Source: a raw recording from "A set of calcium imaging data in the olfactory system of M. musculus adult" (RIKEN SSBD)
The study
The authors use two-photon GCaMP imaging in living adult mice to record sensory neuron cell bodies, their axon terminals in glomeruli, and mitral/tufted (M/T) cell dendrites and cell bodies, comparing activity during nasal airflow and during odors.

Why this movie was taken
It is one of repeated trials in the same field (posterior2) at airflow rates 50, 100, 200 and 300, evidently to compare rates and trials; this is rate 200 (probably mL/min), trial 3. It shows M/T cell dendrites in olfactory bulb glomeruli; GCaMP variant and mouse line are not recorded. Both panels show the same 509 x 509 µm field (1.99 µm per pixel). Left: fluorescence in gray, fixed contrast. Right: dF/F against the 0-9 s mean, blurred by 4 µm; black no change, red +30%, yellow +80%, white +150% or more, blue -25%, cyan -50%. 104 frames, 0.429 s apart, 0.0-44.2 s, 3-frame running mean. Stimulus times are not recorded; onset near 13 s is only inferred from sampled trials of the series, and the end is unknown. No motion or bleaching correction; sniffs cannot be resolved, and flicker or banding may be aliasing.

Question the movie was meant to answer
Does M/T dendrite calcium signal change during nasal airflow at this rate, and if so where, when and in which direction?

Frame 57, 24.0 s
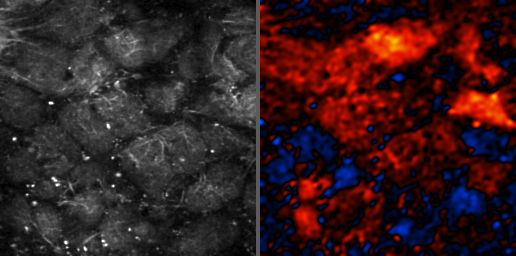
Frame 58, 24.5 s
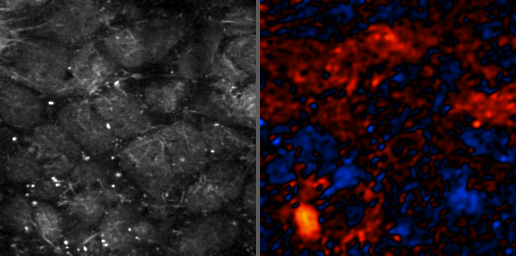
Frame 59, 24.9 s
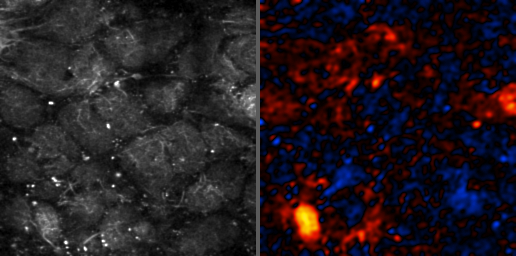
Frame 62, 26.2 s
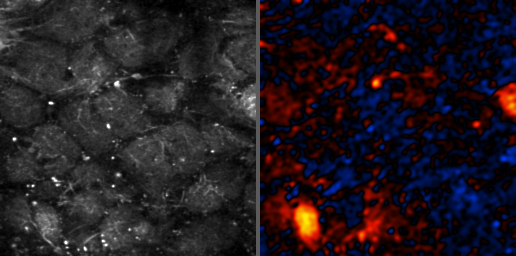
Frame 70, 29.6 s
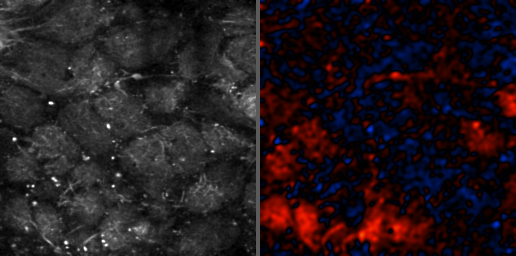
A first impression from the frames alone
Two separate tufts switch on as airflow excitation collapses and stay active for seconds (OFF-type responses). Seen: the corner tuft was about 10% low during flow. It rose from 24.0 s, peaked near +75% and faded over several seconds. The right-edge tuft was near baseline during flow and rose from 24.9 s to about +50%. Both brightened in the raw fluorescence with glomerular outlines while most other tufts were losing signal. The corner tuft began rising while the top-centre glomerulus was still about +30-55%, so its trigger is probably the fall in drive rather than a complete return to rest. The notes say sibling trials repeat both rises, and that in the rate-50 trial the two differed in timing. Inference: there may be two mechanisms, release from lateral inhibition in the corner tuft and an offset-locked input (pressure release or a flow-suppressed sensory input) in the right-edge tuft.

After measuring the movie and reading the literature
Some smell-circuit dendrites light up when airflow stops
In one imaged field, a dendritic cluster that is quiet in strong nasal airflow, and another that responds partly to it, brighten within about a second of the apparent end of airflow in all six trials examined, while several neighbours follow more slowly; the cause is untested.

What cannot be tested here comes first: flow timing and breathing were not recorded, duration seems constant, and everything comes from one field. The end of flow is inferred from the collapse of most tufts at about 23.5-24 s.

As they collapse, others switch on. In the main movie the lower-left tuft, slightly below rest in flow (-0.12), climbs from 24.0 s to +1.14 at 25.3 s and fades over seconds; the right-edge tuft reaches +0.57 at 25.7 s. Dendritic tufts visibly brighten in place. Both rises occur in 6 of 6 movies, the corner at frame 56-57 and the right edge at frame 58-59. In a blind tiling, 18 of 256 tiles are OFF in all five movies opened, against none above the same amplitude in a pre-flow window. Shift, focus, bleaching and clipping do not account for it. The running mean could blur timing by a frame, not create rises lasting seconds.

Several measurements go against the first report. The response is not limited to two tufts: a slower group in the lower-left, lower-middle and left edge peaks near 28-30 s. The right-edge tuft is an ON-OFF tuft, with an onset transient in 6 of 6 and up to +0.98 during flow at 300, some perhaps bleed-through. The corner tuft is below rest late in flow in 4 of 6 movies, but +0.17 at rate 100 and +0.65 at rate 50.

That rate-50 trial is informative. As surrounding tufts adapt, the corner tuft becomes active during flow, as weaker inhibition or a low-flow-tuned input would give. At the collapse it steps by a further +1.05, with field excitation already at rest; the step at rate 200 is +1.21 to +1.29. So loss of visible neighbour excitation is unlikely to be the only trigger. This rests mainly on one trial, and inhibition from outside the field, rebound or indicator non-linearity remain possible; the triangular glomerulus also lost a small residual signal then. I put an offset-locked input (pressure release, resumed breathing or back-flow) at about 45% and disinhibition or rebound at about 35%. The proposed two mechanisms, one per tuft, are not supported.

The nearest known result is PMC13066794: odor-OFF ensembles in M/T dendrites lasting seconds, with release from inhibition suggested. PMC3578271 showed true offset-locking and rebound in juxtaglomerular neurons. New here is airflow as the stimulus and its rate dependence, in one field. I found no print report, but the likely source, Iwata et al. 2017, was unreadable and its Figure 1E may show these data. A solid new case of a known kind; varying flow duration while imaging sensory terminals of these glomeruli would decide the mechanism.

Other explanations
1. Release from lateral inhibition or rebound (about 35%). For: corner below rest in flow in 4 of 6; recovery during flow at 50 and 100; rebound known in juxtaglomerular cells. Against: step not proportional to lost field signal; at 50 (1 of 6) the tuft is already +0.65 with neighbours at rest; the right-edge tuft is not below baseline late in flow in 6 of 6. Not excluded: inhibition from outside the field or plane, saturating inhibition, non-linear GCaMP. At 50 the triangular glomerulus still fell from about +0.23 to +0.05 around the step, so some visible input did end then.
2. Resumed natural breathing or room air (about 20%, a form of offset drive). For: the slow tufts last many seconds. No breathing trace, so untested.
3. Fixed delay from flow onset (about 10%). Against: coincides with collapse in 6 of 6. Not excluded, as duration looks constant.
4. Motion, focus or bleaching (under 3%).
5. Spontaneous events (under 1%; 0 tiles above +0.12 in the pre-flow window).
6. Bleed-through contaminates the right-edge ON signal but not its OFF rise, since the triangle is falling.
7. Scan-row timing: nominal half-rise gap corner to right edge 0.43-0.49 s at 200 (n=3), 0.86 s at 100 and 1.16 s at 50 (n=1 each); not measurable by half-rise at 300, where an ON peak interferes. Row order acts against the lag, leaving about 0.25 s or more. A falling ON component could delay the right edge's apparent start at 200-300.

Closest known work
NEAREST: PMC13066794 (opened). Mouse M/T glomerular dendrites, two-photon GCaMP6f: distinct, anticorrelated ON and OFF ensembles lasting seconds; release from odor-evoked inhibition suggested. Same: cell compartment, signal, tuft-wise OFF, duration. Left as new here: the stimulus is airflow itself, the rate dependence of the corner tuft, and a step that does not scale with visible excitation lost, all in one field.
PMC3578271 (opened): juxtaglomerular OFF cells shown to follow odor offset by varying duration (the test missing here); 4/7 inhibited cells rebound. Differs: interneurons, odor.
PMC8059884 (opened): suppressed M/T calcium nearly always mirrors suppressed glutamate input, which favours sensory-input explanations over lateral inhibition. Differs: odor.
PMC11908152 (opened): M/T glomeruli suppressed or non-monotonic with rising odor drive, modelled with inhibition; resembles the corner tuft's rate dependence. Differs: odor; no OFF focus in passages read.
PMC13116878 (opened): airflow contributes to basal glomerular activity; no OFF in passages read.
PMC3027679 (abstract opening only, not opened): flow rate reshapes bulbar odor responses in rat.

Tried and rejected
- Motion, focus, bleaching and clipping: rejected as causes.
- Running mean: blurs edges by about one frame (0.43 s) each way; it cannot make a rise lasting seconds, but it limits every latency claim.
- dF/F scaling: black level and gamma change amplitude, not sign or time; the rise is visible in raw gray frames.
- Frame selection: all 104 frames were used. Single optical plane, no projection.
- Spontaneous events: rejected.
- OFF step proportional to lost field excitation: not found.
- A dark 'background' box responded at onset (+1.3 to +1.8), so it was dropped as a reference.
- Right-edge half-rise at 300 caught an ON peak and was discarded.
- Searches on airflow responses and airflow offset: no airflow-OFF report found.
- Not run: second trials at 50, 100 and 300 (movie limit reached or not listed).

